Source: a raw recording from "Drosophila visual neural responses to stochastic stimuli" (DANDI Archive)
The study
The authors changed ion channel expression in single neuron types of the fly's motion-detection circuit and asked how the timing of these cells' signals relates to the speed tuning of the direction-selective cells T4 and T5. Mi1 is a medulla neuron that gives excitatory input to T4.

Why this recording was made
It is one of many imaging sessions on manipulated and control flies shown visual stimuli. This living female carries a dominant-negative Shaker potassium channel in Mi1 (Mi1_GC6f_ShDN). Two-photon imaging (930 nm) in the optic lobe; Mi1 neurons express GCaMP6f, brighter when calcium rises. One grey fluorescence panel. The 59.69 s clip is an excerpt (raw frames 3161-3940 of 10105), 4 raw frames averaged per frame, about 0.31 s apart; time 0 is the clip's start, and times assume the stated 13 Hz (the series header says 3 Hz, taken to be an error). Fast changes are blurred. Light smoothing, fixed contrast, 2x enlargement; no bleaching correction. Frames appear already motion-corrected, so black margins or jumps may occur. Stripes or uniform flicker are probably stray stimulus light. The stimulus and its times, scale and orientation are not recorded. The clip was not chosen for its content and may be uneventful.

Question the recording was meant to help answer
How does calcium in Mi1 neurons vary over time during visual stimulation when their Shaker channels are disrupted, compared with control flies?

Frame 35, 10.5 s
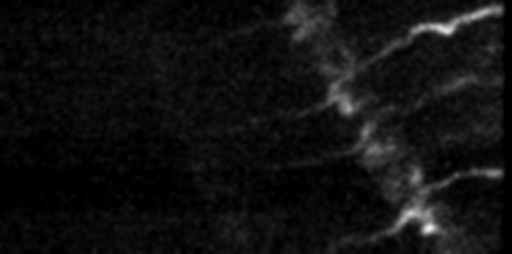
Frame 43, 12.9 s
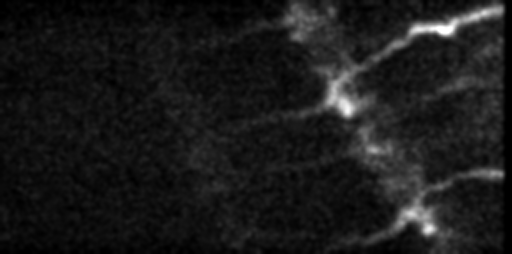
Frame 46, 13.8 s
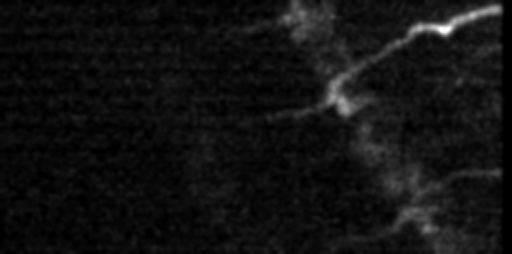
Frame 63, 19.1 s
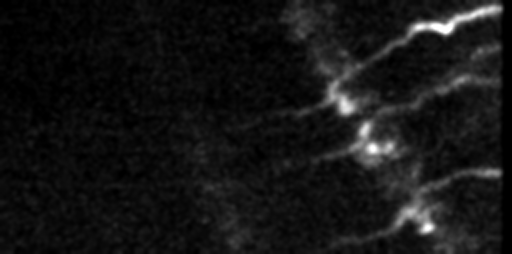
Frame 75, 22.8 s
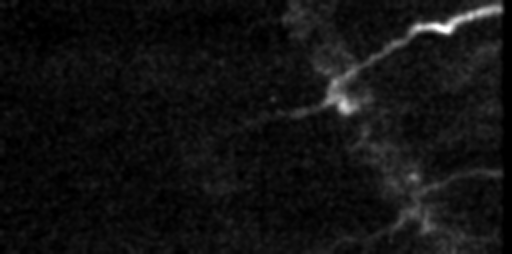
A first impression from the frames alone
Entry to and exit from the high-calcium phase use different sets of structures, as a loop repeating with the stimulus cycle. Seen: during recoveries (about 18.5, 28.9, 47.7, 49.2, 57.8 s) the middle swellings or their outer neurite are relatively sharp, while the thin link into the upper swelling is weak. Near the end of high phases (about 11.7, 22.2-22.8, 44.3, 53.2 s) the upper link, junction and inner neurite are crisp, while the middle cell has melted into diffuse arbor. Within steady epochs the upper column often keeps its normal outline early (15.1, 25.5, 45.8 s) and loses or distorts it later (6.8, 16.9, 27.1, 37.2, 47.7 s). Inference: one slow depth or tilt cycle locked to the 10 s stimulus, perhaps from the fly's own movement, would explain both the middle cell's early lead and the upper cell's late persistence. A true difference in column timing is the alternative. This matters because it could masquerade as adaptation, anticipation or Shaker-dependent kinetics.

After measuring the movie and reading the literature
Neighbouring Mi1 columns fade differently during flicker
In one fly, each of the five complete times the flickering light came back, one visual neuron brightened and then faded within seconds while its upper neighbour faded less, but without a structural marker we cannot say for certain whether cell activity or a small depth movement caused it.

The decisive test, a calcium-independent structural marker or z-stack match, cannot be run on this recording. The cause of what follows is therefore open.

Mi1 neurons carry brightness-increase signals to the motion-detecting T4 cells. The first reader saw that different structures stand out when activity recovers and when it ends, and suspected depth motion locked to the stimulus.

What is seen: stray screen light gives a stimulus clock independent of calcium, alternating about every five seconds between steady light and flicker. In five of five complete flicker epochs the middle Mi1 cell fades more than its upper neighbour, and more than its lower one. For the upper neighbour this holds for all five pairs of time windows tried. The loop of middle cell against upper link, junction and inner neurite has the same sign five of five times and is locked to phase. Within the upper cell, the thin link lags the outer neurite and swelling, five of five. Limits: a free-shift null contains the loop's mean; the upper outer neurite and swelling do not reliably lag the middle cell; the upper cell persisted in four of five epochs only; the top arbor shows no consistent difference; and the automatic test reached p=0.062, its floor.

What is inferred: cell-specific calcium is the leading explanation, at about 0.55. On average the faded middle cell is a scaled copy of its early image (scale 0.36, r=0.988). Its neurite halves without widening or shifting, and the effect survives in still frames and after position regression. But the match drops to 0.57 in one epoch, and shape barely changed in the only candidate focus losses available, in another movie. Shape thus detects sideways motion but is unproven for depth. Depth motion stays at about 0.25, and a mixture, with motion contributing to the upper link, at about 0.2. A small sideways movement does recur in the steady phase, about two seconds before flicker.

In other movies, structure-specific patterns repeated below p=0.05 in two of five, both controls; the same fly's second session was at its floor of 0.062; two other Shaker-manipulated flies showed none. Nothing supports a Shaker effect, though flies are too few. One control also moves with the cycle.

Four-frame averaging cannot create changes lasting seconds; single-plane imaging with prior registration could disguise depth motion. Mi1's transient then plateau is published (PMC13211874). What remains new is a difference between one cell and two neighbours in one fly. The source paper's text was unavailable.

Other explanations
1. Depth or tilt locked to the stimulus (first reader), about 0.25 as main cause. For: cycle-locked sideways motion exists, thin processes are focus-sensitive, the link lag fits. Against: middle cell fades as a whole while both neighbours fade less, which needs an uneven tilt; persists in still frames; measured motion peaks about 2 s before flicker, not across the early/late contrast. Not excluded.
2. Mixture: cell-specific calcium plus small motion affecting the upper link, about 0.2 as the main account. The residual map shows link and inner neurite together and paired edges on the outer neurite, as displacement would give. Slower calcium in thin processes is the alternative: the lower neurite also lags its swelling 5 of 5, but the middle neurite does not.
3. Within the leading explanation, different local light on each receptive field versus different adaptation: about even. Stimulus unrecorded; stray light correlates only 0.3-0.5 with calcium.
4. Shaker-dependent kinetics: below 0.05. No such pattern in two ShDN flies, present in both controls; but too few flies for a genotype comparison.
5. Processing: averaging four frames over 0.31 s can blur but cannot create changes lasting seconds; one fixed contrast and gamma were inverted; 0.027% saturated; no bleaching pattern, because effects reset each cycle. The raw data's earlier registration could hide motion, and a single optical plane could convert depth motion to brightness. The 60 s excerpt limits the count to five.

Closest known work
PMC13211874 (opened): Mi1 GCaMP6f shows a transient then a plateau to full-field light; C2 silencing enlarges the peak, which then slowly decreases; white-noise receptive fields measured. Same: cell type, indicator, fading within a light epoch. Different: cell averages, no neighbouring-cell comparison over flicker epochs, no Shaker manipulation. What is left as new: only a repeatable difference in fading between one Mi1 cell and two neighbours in one fly, cause open.
PMC11450186 (search result only): luminance gain control and spatial pooling in medulla neurons.
PMC7318612 (search result only): z-motion artefacts and their correction in mice.

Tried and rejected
Free circular-shift null did not separate the loop. Cross-correlation lags are mostly zero at 0.31 s, so this is not a fixed delay. Middle cell leading the upper outer neurite or swelling: rejected as inconsistent. Blur of the early image does not reproduce the late middle cell. Shape as a depth detector: no validated positive control. Consistent difference between top arbor and middle cell: not found. Calcium rises on average about 1 s before flicker returns; unexplained, stimulus unrecorded. Control 421 has cycle-locked edge movement, weakening it as evidence for calcium differences.

